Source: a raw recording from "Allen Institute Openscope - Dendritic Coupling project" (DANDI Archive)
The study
The project asks whether coupling between the distal apical dendrites and cell bodies of cortical pyramidal neurons depends on how well visual input matches predictions. Awake head-fixed mice, free to run on a wheel, were habituated to Gabor-patch sequences and natural movies whose patterns were violated in later sessions.

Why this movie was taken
It is one of many recordings in the collection, not chosen for what it shows, and may be uneventful. Female mouse 621602 (Rbp4-Cre;Camk2a-tTA;Ai93, 165 days old), primary visual cortex; GCaMP6f in layer 5 pyramidal neurons, brighter when calcium rises with activity. Two-photon mesoscope, two planes at once: left, nominal depth 17 µm, aimed at apical dendrites; right, 351 µm, aimed at cell bodies. A bright cell can ghost at the same spot in the other panel (crosstalk). Blank screen 0 to 9.8 s, then regular Gabor sequences without violations to the end (four 0.3 s images, 0.3 s blank, repeating every 1.5 s). Recorded running speed is 0 throughout. 160 frames over 42.55 s, each averaging 3 raw frames taken at 11.2 Hz (about 0.27 s), so fast transients are blurred. Motion-corrected and denoised by the authors; contrast fixed but separate per panel, gamma 0.7; panels trimmed and shrunk. Scale not recorded; picture may be rotated or mirrored.

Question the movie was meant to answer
How does calcium activity in each plane behave during a blank screen and during regular Gabor sequences, and how do the two planes relate?

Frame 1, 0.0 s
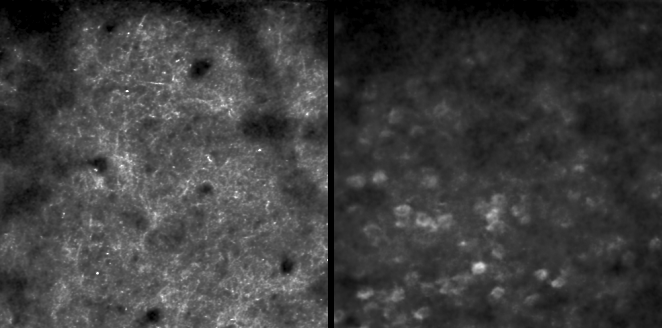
Layer 5 pyramidal neurons are filmed here at both ends. Their cell bodies lie deep in visual cortex, while each sends an apical dendrite up to branch as a tuft near the surface. In general, feedforward input arrives largely on the basal and perisomatic dendrites and feedback on the tuft; back-propagating spikes and dendritic calcium spikes can link the two compartments. GCaMP6f reports the calcium that enters during this activity, and the experiment asks whether the compartments rise together or separately, first without patterned input and then during familiar Gabor sequences.

In the superficial plane, fine labelled processes form a dense mesh with bright points and short segments, as expected for tuft branches cut in cross-section or running in plane. The dark round gaps and broad bands are probably blood vessels and their shadows, which exclude the indicator. In the deep plane, scattered cell bodies appear, several as rings because GCaMP stays largely out of the nucleus.

The screen is blank and the mouse is still. Most cell bodies are dim, and a few, including one especially bright cell low in the field, stand out. They may be spontaneously active or simply express more indicator; one frame cannot tell, nor show which tufts belong to which cells.

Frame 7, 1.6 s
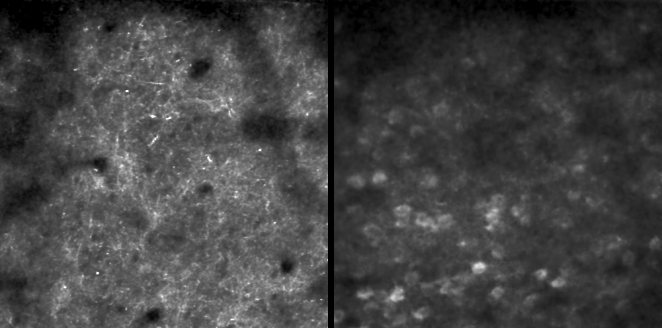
Individual tuft branches are active during the blank screen, so these neurons are not waiting for patterned input. Around 0.8 s a thin process above the vessel gap brightens along a short stretch, then largely fades within about half a second, as expected for a brief GCaMP6f transient. By 1.6 s a different set lights up nearby: two short segments and an oblique one, all within one frame. Their shared timing suggests branches of a single neuron invaded together, by a back-propagating spike or a dendritic calcium spike, though shared synaptic input could do the same.

In the deep plane, one cell body near the lower edge also brightens at 1.6 s, probably from a burst of spikes, while few other somata change much. The diffuse background of both planes swells at the same moment, so these events probably ride on a brief rise in activity across the local network. That shared rise makes the match between tuft segments and soma weaker evidence that they belong to the same cell. A faint brightening directly opposite this soma in the superficial plane may be its crosstalk ghost; the tuft segments have no such partner.

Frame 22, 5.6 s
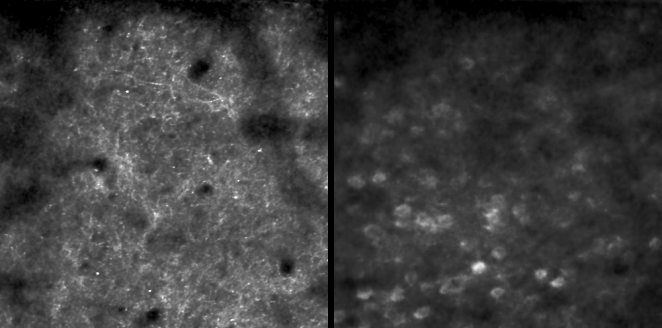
The spontaneous event ends in both compartments, and most of the network stays quiet. The active soma near the lower edge peaks at 1.9 s, is already falling at 2.1 s and is close to its resting level by 3.7 s, as expected if a short spike burst stopped and calcium was pumped out. The tuft segments also peak at 1.9 s but are almost gone by 2.4 s, when the soma keeps over a quarter of its peak. Thin dendrites may clear calcium faster because they have more membrane per volume, but the overlap still does not show that they belong to this soma. The faint superficial patch opposite the soma also fades, which fits crosstalk.

The brightest soma stays steadily bright, so strong expression or raised resting calcium fits better than a single burst.

From about 4 s, oblique tuft branches beside the vessel gap stand out slightly and persist without any transient. The field does not shift, and the denoising borrows from neighbouring moments, so smoothing or a slight focal change is likelier than sustained dendritic calcium. In the deep plane, a small structure beside one ring flashes at 4.5 to 4.8 s and is gone by 5.4 s, too brief for focal drift and probably a real calcium event.

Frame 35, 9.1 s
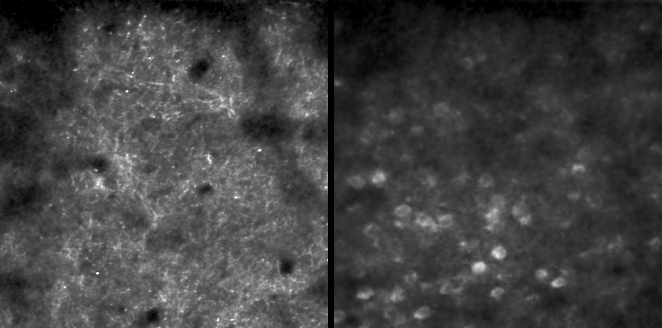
Tuft branches keep producing brief calcium events on the blank screen, in one small territory after another. Two branches that converge beside the vessel brighten together by 6.2 s, peak along their length at 6.4 s and are near their earlier level by 7.5 s. A short segment far across the field flashes with them at 6.4 s, so one wide tuft may have been invaded by a regenerative dendritic event or back-propagating spikes. The slight glow of these branches before and after the peak lasts a similar time on both sides, as temporal smoothing would leave. At 8.6 s short processes next to the fork brighten without it, so they probably belong to another neuron.

At 6.7 s a soma near the lower edge also brightens, then dims by 7.5 s. It starts two frames after the fork, too late to be the source of that event by back-propagation, so the near match may be chance.

At 9.1 s, still before the Gabors, several somata rise in the same frame, most strongly the neighbour of the steadily bright cell, while the diffuse background of both planes swells. Single cells stand out sharply against steady neighbours, so shared spontaneous input to the local network fits better than a focal shift.

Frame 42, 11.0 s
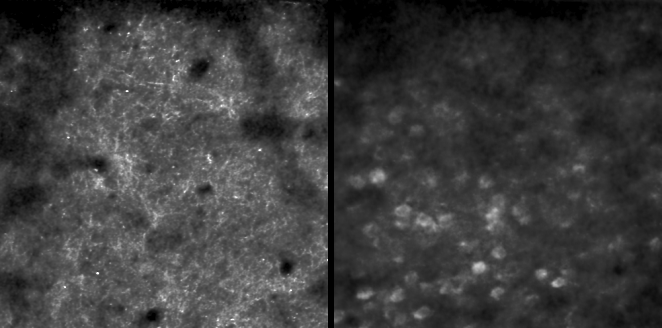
Single layer 5 neurons fire just before the change from blank screen to Gabors, within a modest spontaneous swell of the whole population. The neighbour of the steadily bright soma climbs further to 9.4 s, then falls to a dim ring by 10.2 s; two weaker somata that rose with it fall too. The diffuse background of both planes peaks at about 9.4 s and is falling when the first Gabor appears, so the swell is not a visual response, and no abrupt rise follows the onset.

Two other somata, well apart from each other, brighten sharply together at 9.6 s and both peak at 9.9 s. One is near rest by 10.7 s; the other decays more slowly. Their rise begins just before or at the first Gabor, too early for a secure visual response, although the image could have prolonged their firing. Shared spontaneous input is equally possible.

No tuft branch makes a matching strong event, and the processes near the fork dim slightly. A faint superficial patch opposite the stronger soma is probably crosstalk, so these bursts offer no clear evidence of tuft coupling. Their own tufts may lie outside this plane or field.

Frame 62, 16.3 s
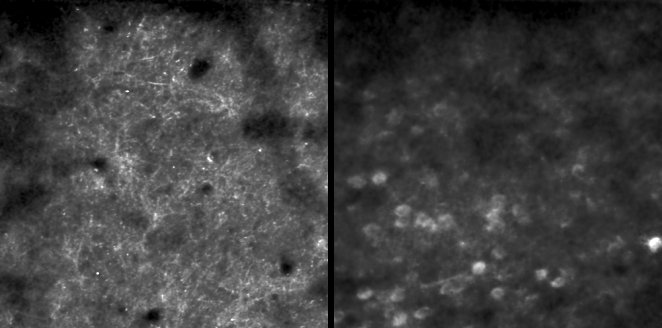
Layer 5 somata stay sparsely active as the Gabors repeat, while small tuft events continue between them. The soma still elevated at 11.0 s settles by 11.8 s, flares again at 15.5 s and has largely decayed by 16.3 s. A second soma at the tissue edge stays dim through 15.5 s, then becomes the brightest cell at 16.3 s. Short extensions beside it also brighten, probably proximal dendrites filling with calcium during intense firing. A soma near the lower edge brightens too. These staggered bursts argue against one response shared by all cells at every sequence, though individual cells may still prefer particular Gabors.

In the tuft, several short processes scattered from beside the small vessel to the tissue edge light up together at 12.8 to 13.4 s with no strong somatic burst in view, and one bright point flashes at 15.0 s. A small branched process near the broad vessel is bright at 15.8 to 16.1 s and gone by 16.6 s. It begins a frame before the edge soma rises and lies away from it, so it is not that soma's ghost, but one coincidence does not show coupling. The superficial patch directly opposite the edge soma probably is crosstalk.

In the deep plane, an oblique process becomes clearer gradually while nearby rings change shape, so slow focal drift fits better than dendritic activity.

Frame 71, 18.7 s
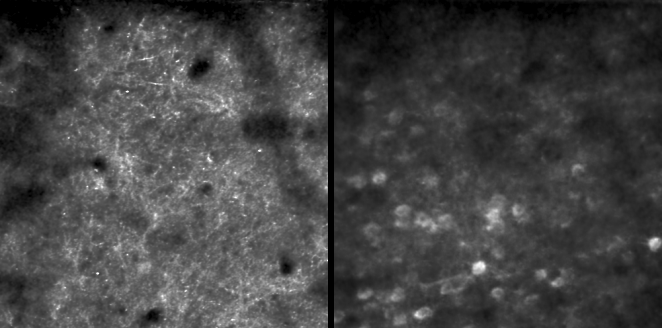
The edge soma fires in separate bursts while tuft branches have an event of their own. Its calcium stays high at 16.6 s, drops by 17.1 s and is low by 17.9 s, then jumps again by 18.2 s, when its proximal processes brighten, and is falling at 18.7 s. The first rise began no later than 0.5 s into a sequence (counting from 9.8 s), the second at least 0.6 s into the next, so the bursts do not repeat at one fixed Gabor position. Spontaneous firing or variable visual drive could explain this.

Tuft segments near the fork and beside the round vessel switch on together at 17.4 s, between these bursts, and have largely faded by 17.9 s. The onset of the sequence at 17.3 s leaves little time for a visual response. At 17.9 s another stretch beside the broad vessel brightens. Neither matches a strong somatic burst in view. In awake mouse visual cortex, layer 5 tuft events confined to one branch or lacking a somatic partner are rare (PMC6974354), so parent cells outside the deep plane are the likelier explanation.

By 18.7 s a ringed soma beside the central cluster and one near the lower edge brighten, probably from new spiking.

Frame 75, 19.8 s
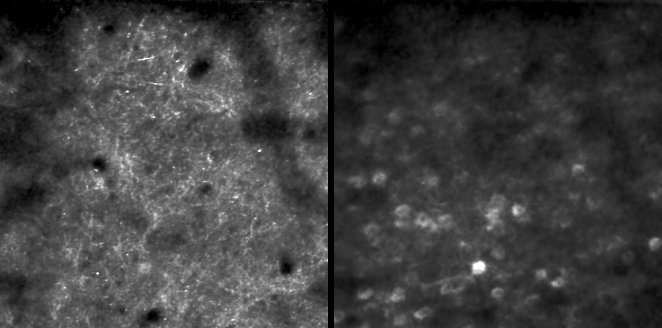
At least four layer 5 neurons burst almost together around the start of a Gabor sequence, the most synchronous strong somatic event so far. By 19.0 s the steadily bright soma, the ringed soma beside the central cluster, one near the lower edge and a fourth, more distant soma have all risen sharply. Most neighbouring cells change far less, so focal shift is unlikely. The first three were already rising in the 18.7 s frame, which spans the sequence onset at 18.8 s; that is very early for a response to the first Gabor, and earlier sequences drew nothing similar. The diffuse background of both planes swells at the same time, so shared spontaneous input is the better explanation.

All but the brightest soma are mostly back down by 19.8 s, while that one stays high longer. High expression may still explain its baseline, but it clearly fires bursts too.

The tuft shows no comparable branch event. Superficial patches opposite the two brightest somata rise and fade with them, as crosstalk would. The short processes beside the round vessel brighten at 19.8 s, after the somatic peaks. These processes also lit up together at 17.4 s, again without a matching soma, so they probably belong to one neuron whose cell body is out of view.

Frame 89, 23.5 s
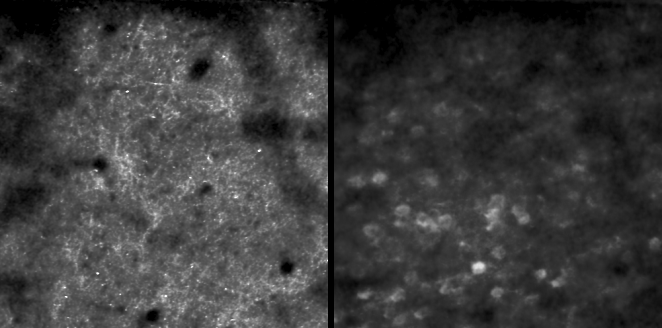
The layer 5 network returns to sparse, cell-by-cell firing after the synchronous burst. The brightest soma declines toward its usual level by roughly 21 s and the ringed soma beside the central cluster becomes dim, with no repeat of their joint burst at the sequences starting at 20.3 and 21.8 s. That weakens a reliable first-Gabor response as its cause and favours shared spontaneous input, although responses can vary or adapt.

Two other somata then fire separately. One far from the central cluster brightens by 21.7 s and stays modestly raised. The cell touching the ringed soma peaks at 22.7 s and is mostly down by 23.5 s, while the ringed soma changes little, so even adjacent cells can fire independently. Two further somata rise weakly in the same frames as this burst, so it was not wholly isolated. The two main rises come at or after mid-sequence, too few to show tuning.

The short tuft processes beside the round vessel peak at 20.1 s and fade by 20.6 s, and no strong tuft event accompanies either burst. The oblique deep process fades gradually, which fits the focal drift.

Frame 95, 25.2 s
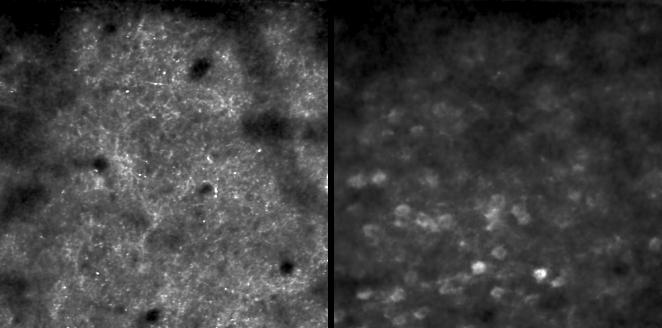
A single layer 5 neuron fires, probably in a spike burst, as a new Gabor sequence begins, while the rest of the population stays near its resting level. A soma near the lower edge holds steady through 24.6 s, brightens at 24.9 s and by 25.2 s rivals the usually brightest cell. Its close neighbour barely changes, so focal shift is unlikely. The rise fits the sequence onset at 24.8 s, but this cell showed no similar rise just after the 23.3 s onset, so visual drive is possible rather than established.

In the tuft, a short process beside the small round vessel lights up by 24.6 s and stays bright through 25.2 s, with a second near the tissue edge joining it. They begin about one frame before the visible somatic rise and lie away from the soma's matching spot, so they are not crosstalk. Both processes were also active at about 13 s, when this soma stayed at rest. Their pairing with this burst is therefore probably chance, and a parent cell out of view fits better.

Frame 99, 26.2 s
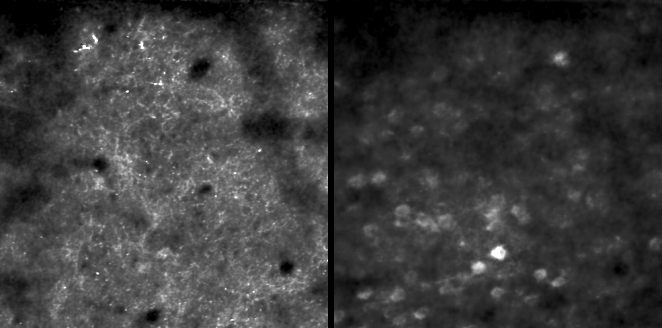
A strong burst in one layer 5 soma overlaps with a vivid tuft event, the closest pairing of large signals in the two planes so far. The neighbour of the steadily bright cell begins to brighten at 25.7 s, becomes the brightest soma by 26.0 s and stays high at 26.2 s, while adjacent cells hold steady. Its rise falls late in the sequence, near the fourth Gabor. A distant soma starts at 26.0 s and is brighter at 26.2 s.

In the tuft, a jagged branch near the tissue edge and a short process nearby switch on together at 26.0 s and stay bright. Back-propagating spikes or a dendritic calcium spike could invade such separate segments of one tuft. The visible order, soma first, would suit back-propagation from the first cell, but that cell's burst at 9.4 s lit neither segment. The distant soma, silent until now, starts in the same frame as the segments and is the closer match, although the segments lie laterally far from both somata and one event cannot exclude another parent neuron. Only the faint superficial patch opposite the brightest soma fits crosstalk.

The soma active at 25.2 s has largely decayed by 25.7 s, and the process beside the small vessel is fading by 25.4 s.

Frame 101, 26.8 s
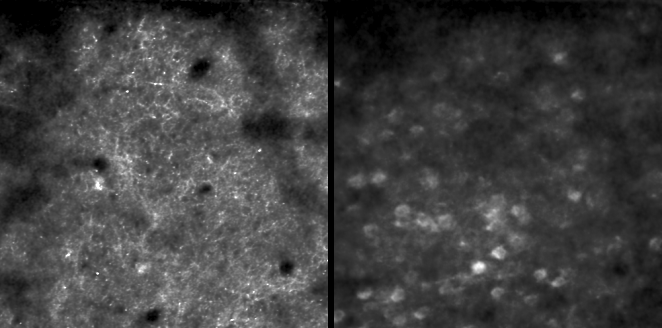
The paired soma and tuft signals end together, and a modest, scattered set of neurons becomes active early in the next Gabor sequence. The neighbour of the steadily bright cell is already lower by 26.5 s and is a dimmer ring by 26.8 s, and the distant soma also declines. The jagged tuft branch is only partly bright at 26.5 s and almost gone by 26.8 s. Both compartments probably stopped receiving new calcium and cleared it, but the shared decay does not show that they belong to one cell.

By 26.8 s, about 0.5 s after sequence onset, the steadily bright soma rises, and two somata far from it become clearer while most neighbours hold steady. Early Gabor drive or spontaneous firing could cause this.

In the tuft, processes beside a round vessel and another short segment brighten at 26.8 s. Opposite the first, a soma rises only weakly, so some crosstalk is possible there; the second has no partner and is probably real dendritic activity. The patch opposite the steadily bright soma fits crosstalk.

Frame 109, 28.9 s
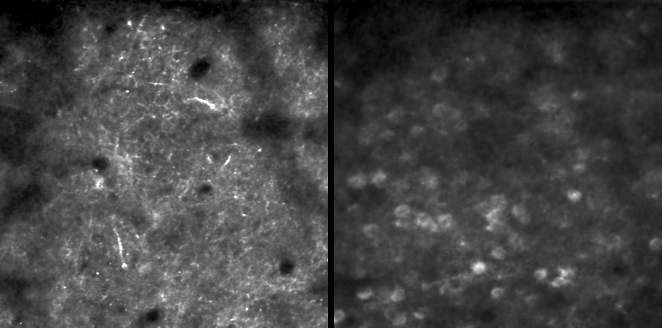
Both planes become busy together in one Gabor sequence, with the broadest tuft activity so far and many modest somatic rises. The tuft events come in successive groups. A hooked branch and two bright spots nearer the margin flash at 28.1 to 28.6 s; a long thin process lights up by 28.6 s and peaks at 28.9 s; and at 28.9 s one arm of the fork beside the vessel becomes intense, with a short segment farther away joining it. Dendritic calcium spikes or back-propagating spikes could invade such stretches, and the staggered starts suggest several parent neurons.

In the deep plane, the steadily bright soma peaks at 27.0 s and then declines, as does its superficial ghost. A soma near the lower edge rises around the 27.8 s sequence onset and peaks at 28.1 s. Several more, widely scattered, brighten briefly at 28.4 s, including a dim, blurred cell body far from the hooked branch that rises with it. An irregularly outlined soma then brightens through 28.9 s, alongside the long process. The diffuse background of both planes is near its highest, so shared network drive could produce these matches without any anatomical link. The second to fourth Gabors could contribute, although earlier sequences evoked nothing comparable.

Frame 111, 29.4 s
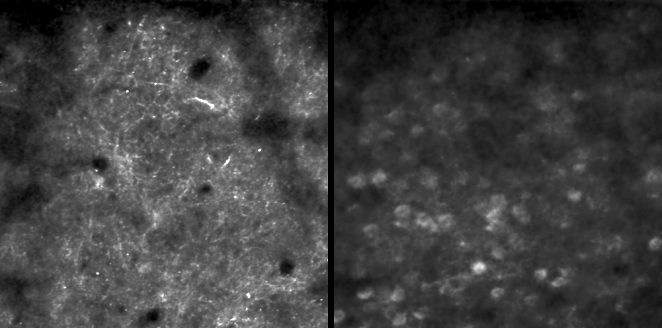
The tuft activity passes from branch to branch, as expected if several parent neurons fired in succession. The long thin process has lost most of its extra signal by 29.2 s, just as the fork arm and the short segment farther away reach their peak together; both are falling by 29.4 s. The fork arm therefore outlasts the long process mainly because it started about a frame later, not because its calcium lingered much longer. In awake mouse visual cortex, branches of one layer 5 tuft almost always rise together (PMC6974354), which supports a shared parent for the fork arm and its companion, and a different one for the long process.

In the deep plane, the irregularly outlined soma falls sharply by 29.2 s and further by 29.4 s, and another soma well above it also dims, probably as their spiking stopped. A ringed soma at the field margin becomes clearer by 29.2 s, around the blank before the 29.3 s onset, and stays modestly raised, so a response to the new Gabor is unlikely to explain its start.

Small tuft processes near the lower edge brighten at 29.4 s. No bright soma lies opposite them, so this is probably new dendritic activity, too close to onset to attribute securely to vision.

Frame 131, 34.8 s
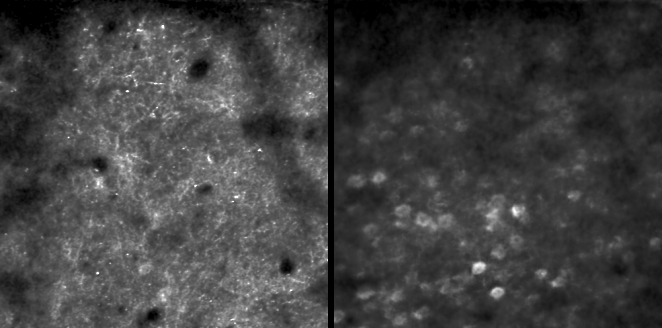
Layer 5 somata fire one after another, and their tuft partners remain doubtful. The fork arm and its distant companion are quiet by 30.2 s, so those branches have cleared their calcium. A soma in the central cluster bursts at 30.5 s, before the 30.8 s onset, together with one near the lower edge; the first is still fading at 32.1 s, and the superficial patch opposite it looks like crosstalk.

A different neighbour of the steadily bright cell, not the one that burst at 26.0 s, is a dim ring at 32.9 s and fully bright by 33.5 s, before the 33.8 s onset, so its burst is not a response to that sequence. Two short tuft segments near the tissue edge light up at 33.7 s, one frame later, and are gone by 34.8 s. They lie laterally far from the soma, so they are no ghost, but neither cell nor segments match the 26.0 s pairing. A single coincidence cannot show coupling.

By 34.5 s the ringed cell beside the central cluster bursts. At 34.8 s the hooked branch and the bright spots that flashed at 28.4 s begin to light up again. Their return as a group suggests one tuft re-activated rather than a focal shift.

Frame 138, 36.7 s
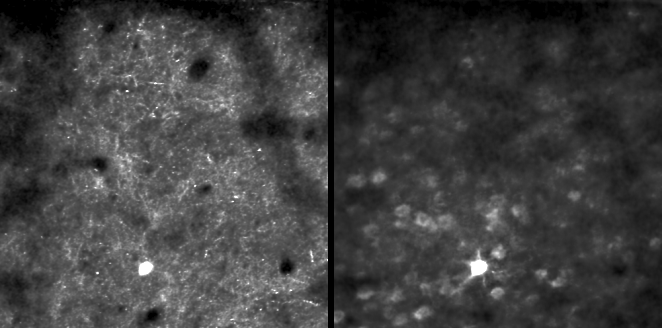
The steadily bright layer 5 neuron fires its strongest burst so far. It is slightly brighter by 35.9 s, climbs steeply at 36.1 s and is still high at 36.7 s, while radiating proximal dendrites fill with calcium and neighbouring somata barely change. Repeated spiking, invading the dendrites by back-propagation, would explain this. The rise comes mid-sequence (onset 35.3 s), but earlier sequences evoked nothing similar. The intense round spot directly opposite, in the superficial plane, is its crosstalk ghost, not tuft activity.

Real tuft events follow different clocks. The hooked branch and its companion spots peak at 35.1 s. The dim, blurred deep soma that rose with them at 28.4 s rises again, which makes a shared parent more plausible, although another distant soma also flashes now. The tissue-edge segments of 34.0 s light again at 35.6 s while the soma active then is only decaying, which weakens that earlier pairing. Three separate segments are bright together at 35.9 to 36.1 s and mostly fade by 36.4 s, while the big burst continues. Two other deep somata rise and fall with them, a better temporal match, though no link is visible. New beaded processes near the tissue edge brighten from 36.4 s, and could belong to any cell.

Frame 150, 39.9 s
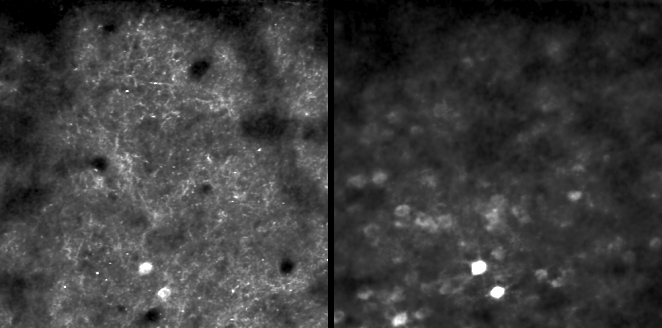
The longest somatic burst begins to subside as three other layer 5 neurons become active. The steadily bright soma and its proximal dendrites stay strongly lit through 38.8 s, across two sequence onsets. The dendrites brighten a second time at 37.7 to 38.0 s, so the cell kept spiking in at least two waves, although display saturation hides changes in the soma. Its dendrites and superficial ghost are clearly dimmer by 39.9 s.

Tuft events come and go meanwhile. The beaded processes are gone by 37.2 s. A short branch at the tissue margin flashes at 37.7 s. The hooked branch and its companion spots fire a third time, peaking at 38.0 s and fading by 38.8 s, and the dim, blurred deep soma far from them brightens with them and stays raised to about 39.3 s. Three joint events, at 28.4, 35.1 and 38.0 s, with no strong event in either alone, are the best case for one neuron seen at both ends, although the dendrite between them is not traced.

By 39.3 s, around the fourth Gabor, three separated somata have brightened while neighbours stay steady. The distant one soon falls; the two near the lower edge climb further. Shared input or similar tuning could explain this, but no comparable tuft surge accompanies it. The new superficial patch opposite the strongest soma fits crosstalk.

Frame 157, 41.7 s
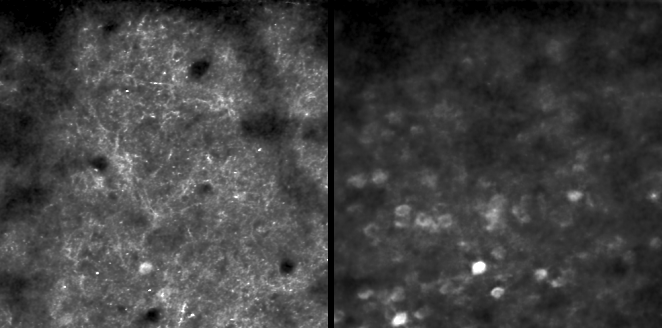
Layer 5 somata hand activity from one to another across two more Gabor sequences, and a tuft event returns at the end. The neighbour of the steadily bright cell that also burst at 33.5 s stays intense through 40.4 s, then becomes a dimmer ring by 41.2 s as calcium is cleared, and its superficial ghost fades with it. Another soma rises at 40.1 s, just after the 39.8 s onset, peaks at 40.4 s and has largely decayed by 41.2 s. It barely changes after the 41.3 s onset, so any visual response is unreliable.

The steadily bright soma's dendrites and ghost keep fading, consistent with its long burst ending. The soma at the lower edge brightens again by 41.5 s, and the distant one by 41.7 s, probably from fresh spiking; a small soma at the tissue edge rises with it.

At 41.7 s, short tuft segments near the lower edge light up with no bright soma opposite, so this is probably real dendritic calcium. It coincides with the distant soma's rise, but they are far apart laterally and no link is visible. Oblique tuft branches and deep rings sharpen more gradually, as focal drift would produce.

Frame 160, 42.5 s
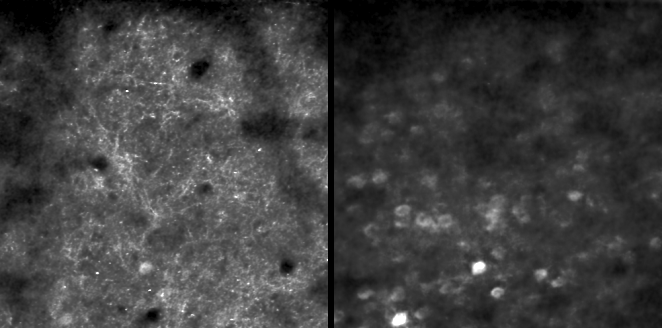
The last tuft event ends while a deep soma stays active, so the two planes part company again. The short segments near the lower edge remain bright at 42.0 s, fade sharply by 42.3 s and are mostly gone by 42.5 s, as expected once calcium entry stops. The small soma at the tissue edge loses its signal over a similar period, but the two remain far apart laterally with no visible link. The lower-edge soma stays bright throughout, probably through continued spiking, and the faint superficial patch opposite it fits crosstalk.

A dim soma high in the deep plane brightens modestly at 42.3 to 42.5 s, around the fourth Gabor and the following blank, while its neighbours hold steady.

Across the movie, both planes show sparse, staggered events before and during the Gabors, and no single cell responds at every sequence. The diffuse background of the two planes rises and falls together, and in the sequences after about 26 s it is slightly higher in mid-sequence than around the blanks. One dim soma fired with the same hooked tuft branches three times, which suggests coupling, but without a traced dendrite these frames cannot establish it.

